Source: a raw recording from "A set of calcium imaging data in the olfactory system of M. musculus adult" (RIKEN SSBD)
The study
The authors use two-photon GCaMP imaging in living adult mice to compare activity during nasal airflow and during odors, in sensory neurons, their axon terminals, and mitral/tufted cells.

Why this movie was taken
It is one of a series of short scans of the dorsal olfactory bulb, recording ongoing activity with no odor listed. The mouse is anesthetized; GCaMP3 (brighter when calcium rises) reports mitral/tufted cell dendrites in glomeruli. Both panels show the same 509 x 56 µm strip, 0.66 µm per pixel. Top: fluorescence in gray, fixed contrast, lightly smoothed. Bottom: dF/F after a 5 µm blur: black no change, red +12%, yellow +32%, white +60% or more, blue -10%, cyan -20%. The reference is the mean of the whole movie, not a quiet baseline, so blue means below that mean. Detector offset is not subtracted, and motion and bleaching are not corrected. 120 frames, 0.061 s apart, 0.0 to 7.3 s from the recording start. Sniff times and airflow condition are unknown; no label marks individual glomeruli.

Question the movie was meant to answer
Without a listed odor, does the calcium signal in these dendrites change over a few seconds, and if so where and with what timing?

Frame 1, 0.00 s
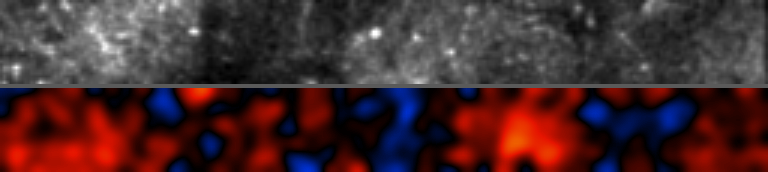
Mitral and tufted cells, the output neurons of the olfactory bulb, each send an apical dendrite into one glomerulus, where its tuft receives glutamate from sensory axons that share one receptor type. Inputs, local excitation between sister tufts and inhibition from periglomerular and other interneurons together set when the tuft depolarizes, and calcium entering through voltage-gated channels and glutamate receptors brightens GCaMP3. In other work, sensory neurons also respond to airflow pressure, so breathing can drive glomeruli without added odor; the scan asks whether such ongoing activity appears here, and where.

The strip crosses several patches of bright, finely textured neuropil, probably glomerular tufts, separated by dimmer stretches that may be periglomerular borders or weakly labelled glomeruli. Resting brightness reflects indicator amount as well as calcium, so it does not rank activity.

Calcium already looks uneven. The brightest patch, at one end, sits roughly 10-15% above its movie mean, and part of the central neuropil reaches about 20%, while its neighbouring part lies at or slightly below its mean. That split suggests two separately driven glomeruli within the central patch. The scan may have begun during or just after a modest activation, but one frame cannot separate that from noise, motion or early, unbleached fluorescence.

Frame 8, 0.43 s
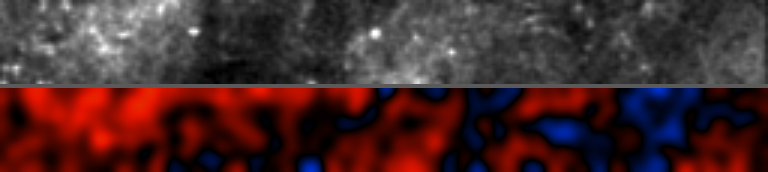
Calcium in the brightest tufts probably falls and rises once rather than staying level. Averaged across the core of the patch, fluorescence goes from about 9% above its mean at 0.06 s to just below it at 0.24 s, and back to about 10% by 0.37 s. The dim stretch beside the patch follows in step, while the far-end tufts change by only a few percent, so the swing is strongest locally. GCaMP3 releases calcium with a half-time of about 0.13 s at body temperature [PMC4630588], fast enough for such a fall, and input timed by a breath could drive it. Small axial movement is the alternative, although the neuropil texture stays in place; one cycle cannot decide.

The central part that started near 20% behaves differently. It stays slightly above its mean while its neighbours dip, then is close to its mean by 0.43 s, when the adjoining bright part is modestly above. That slower loss fits calcium being cleared after earlier input to one tuft, but it falls in the first moments of scanning, when early unbleached fluorescence could add to it. The contrast therefore gives only weak support for two separately driven glomeruli.

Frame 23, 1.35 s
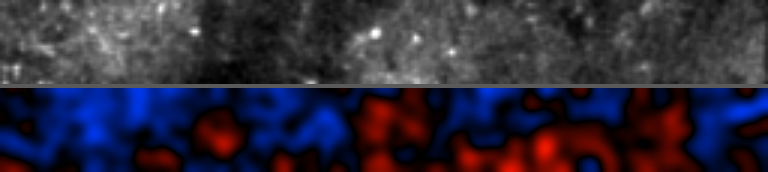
Calcium in the brightest tufts keeps cycling. Their fluorescence is low at about 0.67, 1.0 and 1.35 s and high at 0.80 and 1.16 s, swinging roughly 5% either side of the mean across the patch, and the dim stretch beside them moves in step. Repeats about 0.36 s apart are slow enough for GCaMP3 to follow and lie within the 2-4 Hz breathing of anesthetized rodents, whose tufted cells often lock to the sniff even without odor [PMC7378796]. Breath-timed airflow input is therefore plausible; tissue moved by the same breaths could produce a similar rhythm.

The bright central tufts have a slower calcium rise of their own. They climb to about 7% above their mean by 0.67 s, up to 12-16% in places, exactly when the brightest patch is low, then decline unevenly to near their mean by 1.29 s. Opposite timing rules out a uniform brightness change and favours separate input to that glomerulus, with a later bump at 1.10 s.

The extreme far end rises briefly to about 6% at 0.61 s and falls below its mean by 1.29 s, while the far-end tufts beside it stay 1-4% below until a slight rise now.

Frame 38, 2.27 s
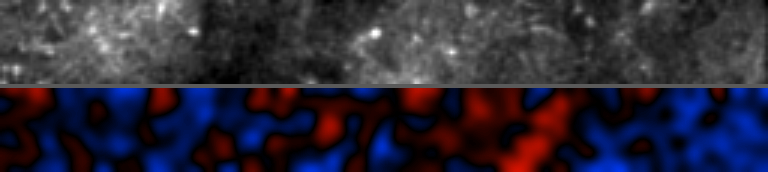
Calcium probably rises together across one glomerulus in the bright central neuropil. From 1.41 s its tufts brighten over an area about 75 µm wide, averaging 7% above their mean at 1.47 and 1.53 s and 12-17% in places, then decline through 1.65 s to near their mean by 1.71 s. A rise over one or two frames with a fall lasting about 0.2 s fits GCaMP3, whose half-time of calcium release is about 0.13 s when warm [PMC4630588]. The rise follows the patch's extent, as shared sensory input would. A smaller elevation appears in the far-end tufts at 1.47 s, so a common trigger such as a breath is possible.

The brightest patch is also high at 1.53 s, but this is one peak of its own repeating cycle. It is low at 1.77 s, high at 1.90 s and lowest at 2.09 s, averaging 7-8% below its mean, then recovers to near its mean at 2.20 s. The bright central tufts no longer follow these later reversals closely.

The dimmer central neuropil, away from the brightest patch, stays slightly elevated from 2.14 s through now, possibly reflecting weak ongoing input. The far end is again at or below its mean.

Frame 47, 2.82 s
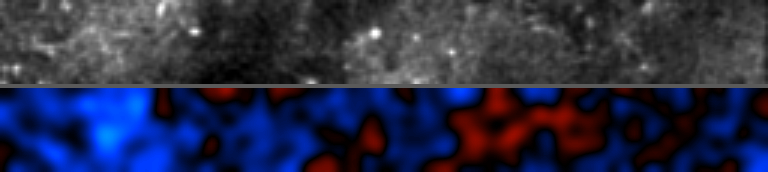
The dimmer central neuropil, away from the brightest patch, now gives a good candidate for real tuft calcium. Its weak elevation gathers into a compact area about 65-80 µm across, a plausible size for one glomerulus, averaging 4-6% above its mean and reaching 11-14% in places from 2.33 to 2.57 s. It weakens by 2.64 s, is patchy and near its mean at 2.70 s, and is only slightly raised now. A signal held for about 0.3 s fits GCaMP3, and sister tufts sharing sensory input would brighten together like this. The input could be airflow-driven or spontaneous; without sniff times these cannot be separated.

The brightest patch keeps to its own faster cycle: about 6% below its mean at 2.45 s, slightly above at 2.57 s, and about 8% below now. The central area stays raised through the first of these lows, so a uniform brightness change cannot explain both. Reversals at this pace are within GCaMP3's reach, so breath-timed calcium in the patch is possible, as is local tissue movement. The far end stays mostly just below its mean, without a response.

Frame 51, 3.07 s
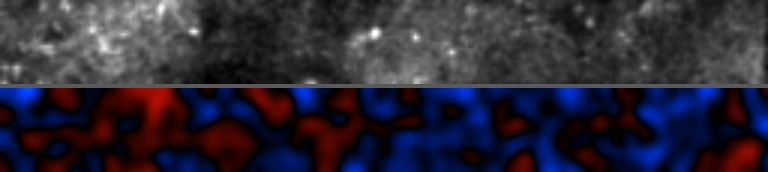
The brightest tufts complete another cycle of a rhythm that has run since recording began. They go from about 8% below their mean at 2.82 s to about 6% above at 3.01 s, and are only slightly raised now. Their lows have fallen close to every 0.36 s from the start, including 2.09, 2.45 and 2.82 s, with departures of about one frame. That is near 2.8 per second, within the 2-4 Hz breathing of anesthetized rodents, in which most tufted cells lock to the sniff without odor [PMC7378796]. Airflow-driven input to this glomerulus is therefore a good candidate, and GCaMP3 can follow such a pace. The dim neuropil beside the patch rises with it, which could be weakly labelled tufts, scattered light from the patch or respiratory movement. Without a breathing record the cause stays open.

The dimmer central tufts lose their calcium signal over the same interval. Their elevation shrinks to a narrow strip at 2.88 s, is patchy at 2.94 s, and is near or below its mean from 3.01 s. That fade over a few hundred milliseconds fits calcium clearance after a brief, weak input, though its small size keeps this tentative.

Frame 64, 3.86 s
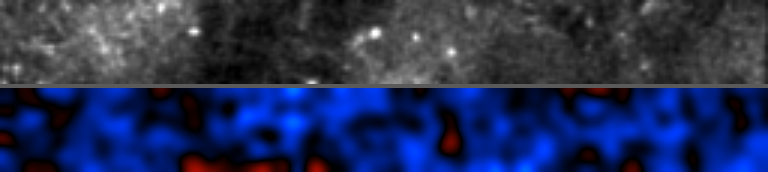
The far-end tufts, in dim neuropil toward the opposite end, show a weak and probably real calcium rise. An area about 60-80 µm wide climbs from 3.30 s, reaches 8-10% above its mean in places at 3.44 s and is back near its mean by 3.62 s. Its smooth rise and fall over about 0.3 s fits GCaMP3 and brief input to one glomerulus. The dimmer central tufts brighten by about 4% at 3.19 s, mostly for one frame; their order does not establish activity spreading between glomeruli.

The brightest patch keeps its rhythm, high at 3.37 and about 3.7 s and low at 3.19, 3.56 and 3.86 s, so the far-end rise peaks within a frame of one of its highs. That fits a breath reaching both, but a single coincidence proves little.

By 3.86 s nearly the whole strip averages 4-6% below its mean. In the central tufts, far-end tufts and extreme far end this low develops over about 0.2-0.3 s, and only then does the brightest patch join it, on the falling side of its own cycle. A common fall in activity, changed excitation or movement could lower the other tufts together. A process at the strip's edge brightens sharply at 3.50 s, where a slight shift into view could suffice.

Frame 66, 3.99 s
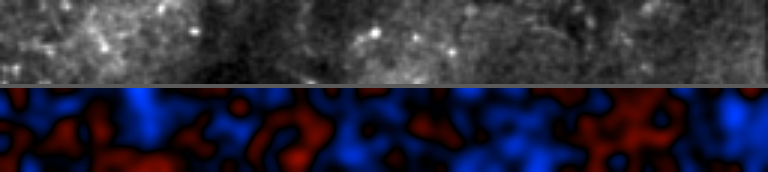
The tufts leave the shared low at different rates. The brightest patch and the dim stretch beside it are about 3-5% below their means at 3.93 s and near them now, on the rising side of the patch's cycle. The central tufts recover only partly, and the extreme far end stays about 3% low in both frames. A return of excitation or focus alone would be expected to lift these areas more evenly, so several processes probably overlap here: the patch's rhythm, new local input and a slower common recovery.

Dim neuropil toward the opposite end changes most independently. It moves from about 3% below its mean to slightly above over about 70 µm, a plausible size for one glomerulus and the same region that rose at 3.44 s, while the tissue beyond it stays low. Renewed sensory input to those tufts could do this, but so far it is a single-frame change. The brightest patch itself is mixed, with no coordinated rise across its tufts yet.

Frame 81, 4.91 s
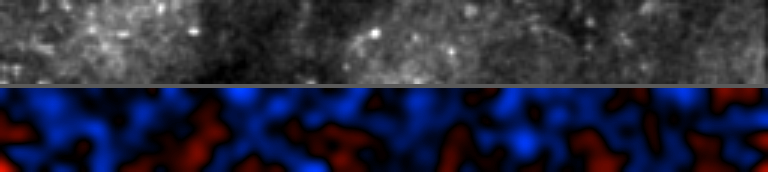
Mitral and tufted dendrites in the far-end tufts give the strongest candidate so far for a calcium transient. The weak rise at 3.99 s was its start: by 4.17 s an area up to about 80 µm wide, strongest over about 40 µm, reaches 13-17% above its mean. It stays high at 4.29 s while the brightest patch drops below its mean, so a uniform brightness change cannot explain it. Its compact extent and fairly sharp outer border suit tufts sharing one glomerulus's input, airflow-driven or spontaneous. It falls to near its mean by 4.42 s, a decay of about 0.2 s that GCaMP3's warm half-time of about 0.13 s allows [PMC4630588]. The same area rose weakly at 3.44 s, so the input recurs.

The bright central tufts rise next, within about one frame at 4.47 s, average 3-5% above their mean until 4.72 s and are at or below it from 4.84 s. The dimmer central neuropil beside them is low at the same time, with a clear border between the two, which supports separate input to two glomeruli. The succession does not show spread between them. The brightest patch continues its cycle, high near 4.11, 4.42 and 4.78 s.

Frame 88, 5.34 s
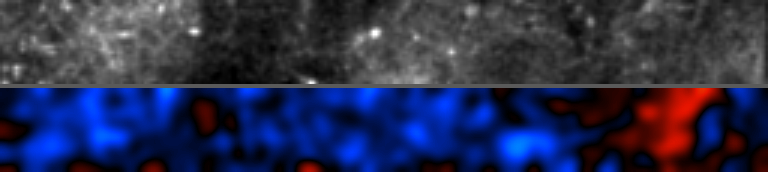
Mitral and tufted dendrites near the far end show another convincing calcium transient. Scattered weak elevation at 4.97 s gathers by 5.03 s. By 5.15 s it forms a compact area about 70 µm wide reaching 14-17% above its mean, and parts are still about 10% up at 5.34 s after a gradual decline. A rise over about 0.15 s with slower loss fits GCaMP3, and the size suits sister tufts sharing input within one glomerulus. The neuropil texture stays in place, and the signal persists while much of the strip dims, so focus or excitation changes alone explain it poorly.

The same tufts rose at 3.44 and 4.17 s. The intervals, about 0.7 and 1.0 s, are near two and three cycles of the brightest patch, and each peak comes within a frame of a patch high. These tufts may respond on some breaths only, but three events are few.

The brightest patch is low at 5.03 s, near its mean at 5.15 s and low again now, as its cycle predicts. The central tufts, which do not share that rhythm strongly, sink to about 5-6% below their means by 5.27 s. Lateral inhibition could contribute, but the 4.17 s event brought no such low.

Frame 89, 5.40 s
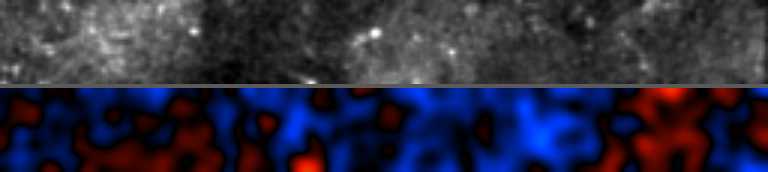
Calcium in the far-end tufts is probably still clearing. Their strongest parts fall from about 10% to 6-8% above their mean and become patchier, but the elevation stays in the same area about 0.25 s after its peak. With a half-time of calcium release near 0.13 s for warm GCaMP3 [PMC4630588], that pace is what a brief input to one glomerulus should leave behind, although a single-frame drop this size is small.

The brightest patch moves from about 5% below its mean to near it, the rising side of its regular cycle, so breath-timed input or respiratory movement could both explain it. The bright central tufts recover only slightly, and their dimmer neighbours, between them and the far-end tufts, stay about 5% low, so this is not a broad return across the strip. Lateral inhibition from the active far-end tufts could hold them down, but it is not shown. A small rise in the dim stretch beside the brightest patch sits on a bright process at the strip's edge, where a slight shift could produce it.

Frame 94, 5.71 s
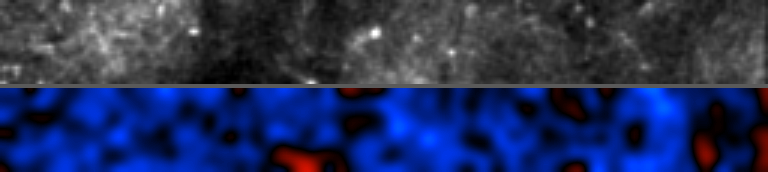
The far-end tufts lose their remaining calcium signal and then fall below their earlier level. The elevation breaks up by 5.46 s, and the area averages about 5% below its mean at 5.65 s and 6% below now, with parts near 10%. Before the transient it sat close to its mean, so clearance alone would not carry it this low. Inhibition after the input, a pause in sister-tuft firing or a shared dimming could add to the fall. Neuropil beyond the area's outer border stays near its mean, consistent with a separate glomerulus there and against a uniform loss.

The brightest patch passes through one more cycle: it averages 6-7% above its mean at 5.46 and 5.52 s, weakens at 5.58 s and is about 6% below now. The timing matches its earlier rhythm, and the central tufts stay below their means through its high, so the rise is confined to the patch and the dim stretch beside it. Airflow-driven calcium fits this well; local respiratory movement is not excluded.

The process at the strip's edge stays raised through most of the interval. Local dendritic calcium is possible, but a small displacement could look the same.

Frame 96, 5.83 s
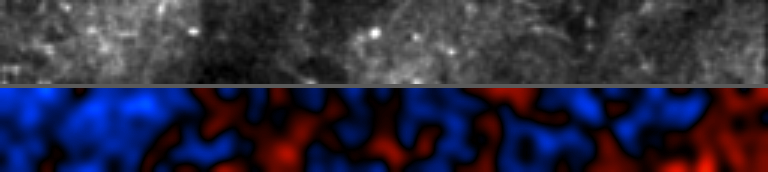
Mitral and tufted dendrites at the extreme far end, beyond the outer border of the earlier active tufts, may begin a separate weak calcium rise. Small raised spots at 5.71 s join by 5.77 s and now cover most of the last 50 µm or so, averaging about 4% above their mean with parts near 8-12%; the strip's edge cuts the area off. The neighbouring far-end tufts move differently, averaging about 6% below their mean at 5.77 s, over 10% in places, before recovering almost to it. That contrast supports two separately driven glomeruli; lateral inhibition could deepen the low, but it is not shown.

The central neuropil and dim stretch return to a patchwork around their means, while the brightest patch reaches the low point of its cycle at 5.77 s and is still about 5% down. Because these areas were low for different lengths of time, their uneven recovery fits the patch's rhythm added to a slower common fall; a local focal shift could contribute. The process at the strip's edge loses most of its elevation by 5.77 s and looks fainter, so a brief displacement explains it better than local dendritic calcium.

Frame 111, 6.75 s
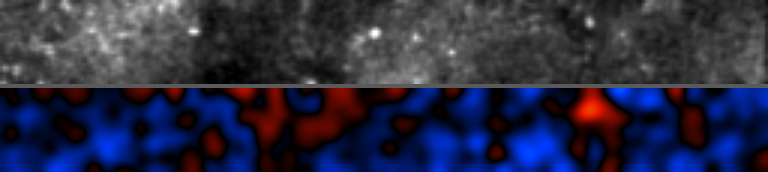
The brightest tufts keep cycling, while other tufts show only brief calcium candidates. The patch is high at about 5.95, 6.26 and 6.63 s and low at 6.07 and 6.44 s, still close to 0.36 s apart, and it is falling again now. The size of its swing varies, averaging only 1-2% above the mean at the first two highs and 6% at 6.63 s, as breath-by-breath input could. The dim stretch beside it again moves in step while the far half does not share the rise. That fits a local airflow-driven glomerulus; local respiratory movement remains possible.

The dimmer central neuropil, about 5% below its mean at 6.13 s, then gains a compact area roughly 50 µm wide, reaching 10-15% above its mean at 6.26 s. The region stays slightly raised from 6.19 to 6.32 s and is lost by 6.44 s, as brief input to one glomerulus could produce.

The extreme far end is near its mean by 6.01 s. Its earlier rise lasted only about 0.2 s, which GCaMP3 could follow, but it was too small to be secure.

A punctate process in the dim gap toward the far end brightens from 6.63 s to nearly 20% now; local dendritic calcium or its shift into focus could explain this.

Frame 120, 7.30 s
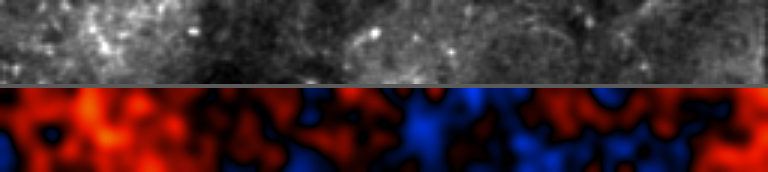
The far-end tufts show a weaker repeat of their calcium rise near the end of the recording. The area that rose at 4.17 and 5.15 s averages 5-6% above its mean from 6.87 to 6.99 s, with nearly the same outline, then fades. The dimmer central tufts brighten slightly with it. The extreme far end follows: about 15% above its mean at one corner by 7.12 s, averaging 9% across roughly the last 50 µm at 7.18 s and still 6% at 7.30 s. Input to a separate glomerulus could do this, but the strip's edge cuts it off and its decay is unrecorded.

The brightest patch is about 7% low at 6.81 s, 7% high at 6.99 s, low at 7.18 s and already about 10% high in the last frame, where its peak may not yet have been reached. Its rhythm therefore runs through the whole recording. A curved process in the central neuropil regains its usual contrast at 6.93 s after two faint frames; its contrast largely follows the brightness around it, so it is weak evidence for focal movement. The punctate process's rise is lost by 6.87 s.

Overall, one glomerulus-sized patch cycles steadily without odor and others rise occasionally. Local calcium explains this pattern better than whole-strip movement, although breathing was not recorded.

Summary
Each mitral or tufted cell sends an apical dendritic tuft into one glomerulus, where sensory axons sharing a receptor excite it and local interneurons limit it. Calcium entering the active tuft brightens GCaMP3, and sister tufts sharing input should brighten together.

Two kinds of change run through the recording. The brightest patch cycles about every 0.36 s from beginning to end, roughly twenty times, usually between 4-10% above and 4-8% below its mean. The dim stretch beside it follows in step, the central tufts only weakly, and the far-end tufts not measurably.

Other tufts rise occasionally. The bright central tufts do so at about 0.67, 1.47 and 4.47-4.72 s, the dimmer central tufts at 2.33-2.57 s, and the far-end tufts at 3.44, 4.17, 5.15 and 6.93 s, in nearly the same area each time. The extreme far end was raised when recording ended. Broad lows at 3.86 and 5.71 s may involve excitation, movement or a common fall in activity.

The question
Yes: without a listed odor, fluorescence changes over seconds, locally and with different timing in different places. The best calcium candidates are compact areas about 40-80 µm wide that rise for about 0.2-0.3 s, reaching 10-17% in places, well above the frame-to-frame noise once averaged over the area. GCaMP3's half-time of calcium release, about 0.13 s at 37 °C [PMC4630588], allows both these transients and the faster cycle.

Movement alone explains the rhythm poorly. It is local, sideways shifts stay below about 0.3 µm, and the most prominent bright point in the central neuropil does not follow it. In three other scans of the series some patches also cycle at 2.7-2.8 Hz while others barely do, and in one scan patches differ in timing by up to about 0.1 s. Local axial movement is not excluded, and without breathing or airflow records sniff timing cannot be assigned.

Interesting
1. The brightest patch's rhythm, 2.76 Hz, lies within the 2-4 Hz breathing of anesthetized rodents, in which about two thirds of tufted but under a fifth of mitral cells lock to sniffing without odor [PMC7378796]. Airflow-driven input is the best explanation; confidence is moderate. Test: record respiration with a calcium-insensitive red marker, then decouple nasal airflow from breathing by tracheotomy.

2. The far-end tufts rose four times, 0.7, 1.0 and 1.8 s apart, each peak within a frame of a high in the brightest patch. They may respond on some breaths only. Confidence is low with so few events. Test: align longer recordings to inhalation, then block the nostril.

3. After the 5.15 s event the far-end tufts fell below their earlier level, and the central tufts sank during it, while the extreme far end stayed near or above its mean. Inhibition could contribute, but the 4.17 s event brought no central low. Confidence is low. Test: map glomeruli with odors, repeat longer recordings and block GABA receptors.

